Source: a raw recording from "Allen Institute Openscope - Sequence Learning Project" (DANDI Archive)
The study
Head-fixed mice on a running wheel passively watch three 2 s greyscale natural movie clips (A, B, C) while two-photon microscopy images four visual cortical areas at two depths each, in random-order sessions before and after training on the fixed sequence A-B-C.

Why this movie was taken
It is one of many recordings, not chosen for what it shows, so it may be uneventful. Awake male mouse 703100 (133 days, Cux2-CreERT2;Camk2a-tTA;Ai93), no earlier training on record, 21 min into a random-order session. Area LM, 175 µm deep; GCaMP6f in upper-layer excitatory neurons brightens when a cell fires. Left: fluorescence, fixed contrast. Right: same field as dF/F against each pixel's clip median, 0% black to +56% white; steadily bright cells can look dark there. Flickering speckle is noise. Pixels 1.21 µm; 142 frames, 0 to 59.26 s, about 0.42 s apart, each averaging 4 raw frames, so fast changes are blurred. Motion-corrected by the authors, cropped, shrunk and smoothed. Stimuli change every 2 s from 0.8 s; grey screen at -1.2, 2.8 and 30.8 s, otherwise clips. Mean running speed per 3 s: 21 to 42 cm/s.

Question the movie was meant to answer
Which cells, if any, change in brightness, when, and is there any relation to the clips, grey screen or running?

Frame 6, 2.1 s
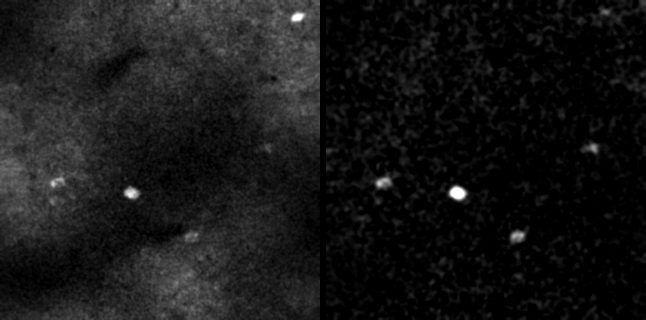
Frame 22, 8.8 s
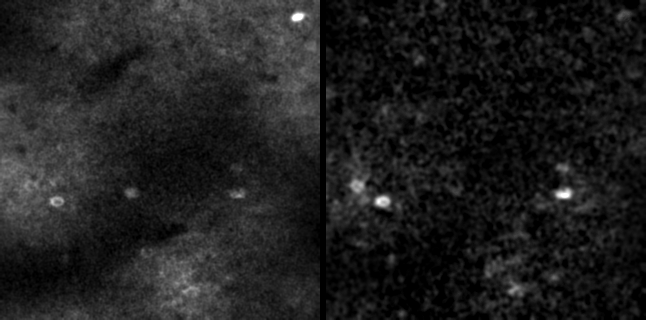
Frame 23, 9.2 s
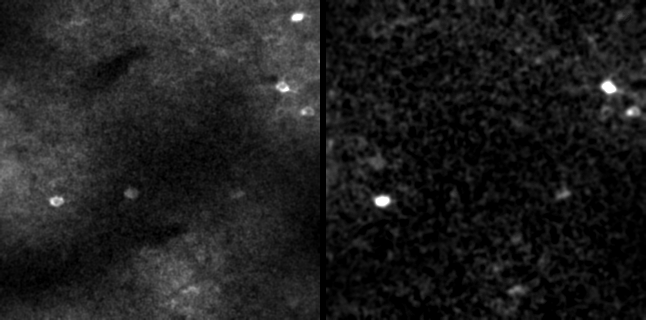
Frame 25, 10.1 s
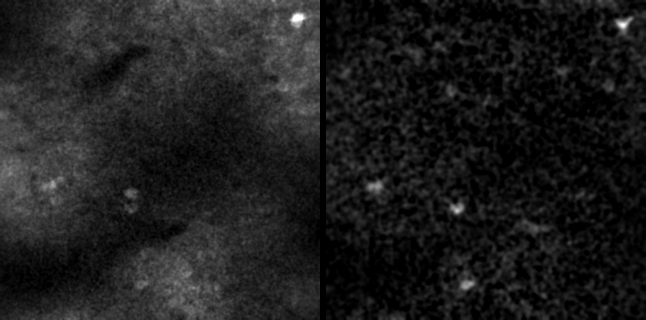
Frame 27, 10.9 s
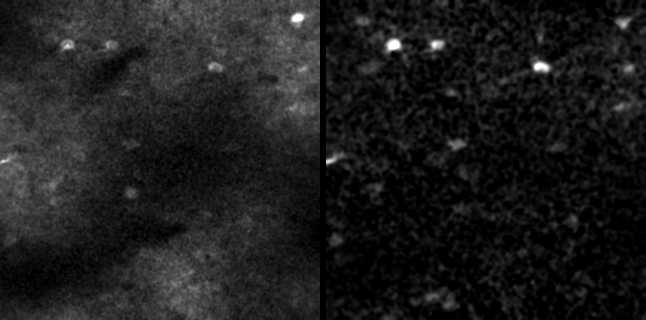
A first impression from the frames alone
One neuron marks a single moment of clip A with variable strength. This soma brightens about 1 s into every showing of A (for example 1.7, 11.8, 45.8, 53.8 and 55.9 s) and the notes record no response to B, C or grey. Amplitude ranges from a weak trace near 51.7 s to saturation at 11.8 and 50.0 s, while phase stays within about half a second. Stable timing with variable gain suggests that feature selectivity and response strength are set by separate factors. The feature in A is unknown.

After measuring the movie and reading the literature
Neuron fires mid-clip A, varying in strength
In one minute of recording, one nerve cell in a mouse's visual cortex lit up about one second into all nine showings of one film clip and not clearly at other times, with nearly constant timing but a brightness varying about 3.5-fold, a response style already known in visual cortex.

What could not be tested comes first: the frames of A, gaze, pupil, spikes and the rest of the session are unavailable, so neither the feature nor the cause of variable strength is known. In the one follow-up possible, the strong response did not repeat: two days later the same place passed threshold on 2 of 11 A showings, averaging +2.8% (p 0.002), against about 30% before.

Within this minute the observation stands. One ring-shaped soma beside the lower vessel brightens in 9 of 9 showings of A and in 0 of 20 complete others, by 15 to 52% against at most 9.6% elsewhere. This held for all nine ROI and neuropil settings; a stricter automatic detector gave 8 of 9. Only two complete grey showings were available. Small bumps at 9.2 s in B and 13.4 s in C remain; field-wide brightening and a neighbour are possible but unproven causes. Motion does not explain the events, and the reported saturation is display clipping. Four-frame averaging blurs timing but cannot tie events to A.

Timing is tight but not exact. The centroid SD is 0.087 s; a perfectly fixed response would rarely show so much (P 0.025 to 0.036), and a true jitter near 0.1 s fits. Amplitude varies with CV 0.32, against 0.08 from measurement.

That selectivity and strength have separate causes is not shown. About ten Poisson spikes per response with fixed drive give the same CV. Amplitude did not follow running or neuropil or seven other A-responding ROIs, but nine showings are few. Adaptation has a weak, non-significant hint (gap rho 0.51, p 0.19), contradicted by recovery at equally short gaps.

The pattern is not special to this cell. Tight, clip-selective ROIs number 7 of 8 here, 9 of 10 in 15626, 4 of 4 in 14827 and 1 of 3 in 15442, but 0 of 2 in AM movie 15608, and none were found in the dim 15000. I therefore claim it for these LM movies and one V1 cell, not for AM. Their amplitude CVs were mostly 0.2 to 0.9.

No paper of this project was found. The nearest opened is PMC8397750, which describes precisely timed V1 episodes of variable strength. PMC8397766 reports event amplitudes changing across sessions, and PMC10619982 near-universal movie-fields in visual neurons. What is left as new is the LM setting and short random clips.

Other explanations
These concern the cause of amplitude variation; probabilities are judgements.
1. Fixed drive with Poisson-like spike counts: about 0.50. For: observed CV equals the median for about 10 spikes. Against: spikes unresolved; fewer than about 4 spikes would give more variation than seen.
2. Shared state gain (arousal, pupil): about 0.17. Against: no correlation with running (rho 0.23, p 0.56) or neuropil (0.18, p 0.64), or with any of 7 other A-responding ROIs (rho -0.38 to 0.48, all p >=0.19). n=9 is weak, and running never stopped.
3. Adaptation or history: about 0.18. For: weakest response (15%) right after the strongest (52%), and gap since last A correlates positively (rho 0.51) but p 0.19, n=8; also a non-significant decline over time (rho -0.55, p 0.12). Against: 52% came after only a 4 s gap; the next 2 s gaps gave 32 and 35%.
4. Gaze position: about 0.10, untestable.
5. Imaging artefact as the source of the A events: about 0.02 (motion, neuropil, saturation checks).
6. Chance pick among many ROIs: about 0.01.

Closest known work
Nearest: PMC8397750 (Xia et al. 2021; passages opened). Mouse V1 L2/3 excitatory neurons, 30 s natural movie, GCaMP6s: short spiking episodes (median 0.66 s) at precise times while firing within episodes varies, across weeks and from trial to trial. Same: stable timing, variable strength, same cell class. Left as new: only setting, i.e. area LM, 2 s clips in random order, one minute.
PMC8397766 (2021; passages opened): V1 natural-movie response events gain or lose amplitude across sessions; resembles the weak response two days later. Differs: V1, weeks.
PMC10619982 (Purandare and Mehta 2023; passages opened): 97% of thalamo-cortical neurons (LGN, V1, AM-PM) have movie-fields; V1 median 157 ms. Differs: different recordings, areas listed do not include LM.
PMC4534383 (abstract only): multiplicative and additive shared variability in visual cortex. Same: gain account. Differs: population model.
PMC7018721 (abstract only): natural images reliably represented by few V1 neurons despite trial variability. Differs: static images.

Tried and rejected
Averaging 4 raw frames, smoothing and shrinking blur time to about 0.4 s and can hide fast structure or add apparent timing spread; they cannot create events tied to A alone. The amplitude spread from this sampling was simulated (CV 0.08) and is too small. The dF/F median and display clipping affect the right panel only; the left panel gives the same result. The 1-minute excerpt could have flattered the cell, which was picked because it looked reliable; the two-day result shows the risk.
Motion rejected: |shift| vs dF/F rho -0.08, p 0.33; largest shift at A peaks 0.30 px. Neighbour bleed-through as source of the A events rejected: neighbour's A peaks are 0.5 to 6.9%, its own events 43 and 59% on 2 of 8 C showings.
AM movie 15608 does not match this field (NCC 0.15); 15626 does (0.67, locally 0.85). The residual +2.8% in 15626 lies between the 95th (1.7%) and 99th (10.7%) percentile of random positions, so persistence is only moderately secure.
My earlier draft called timing measurement-limited and the pattern phase-locked in AM; both were wrong and are corrected.

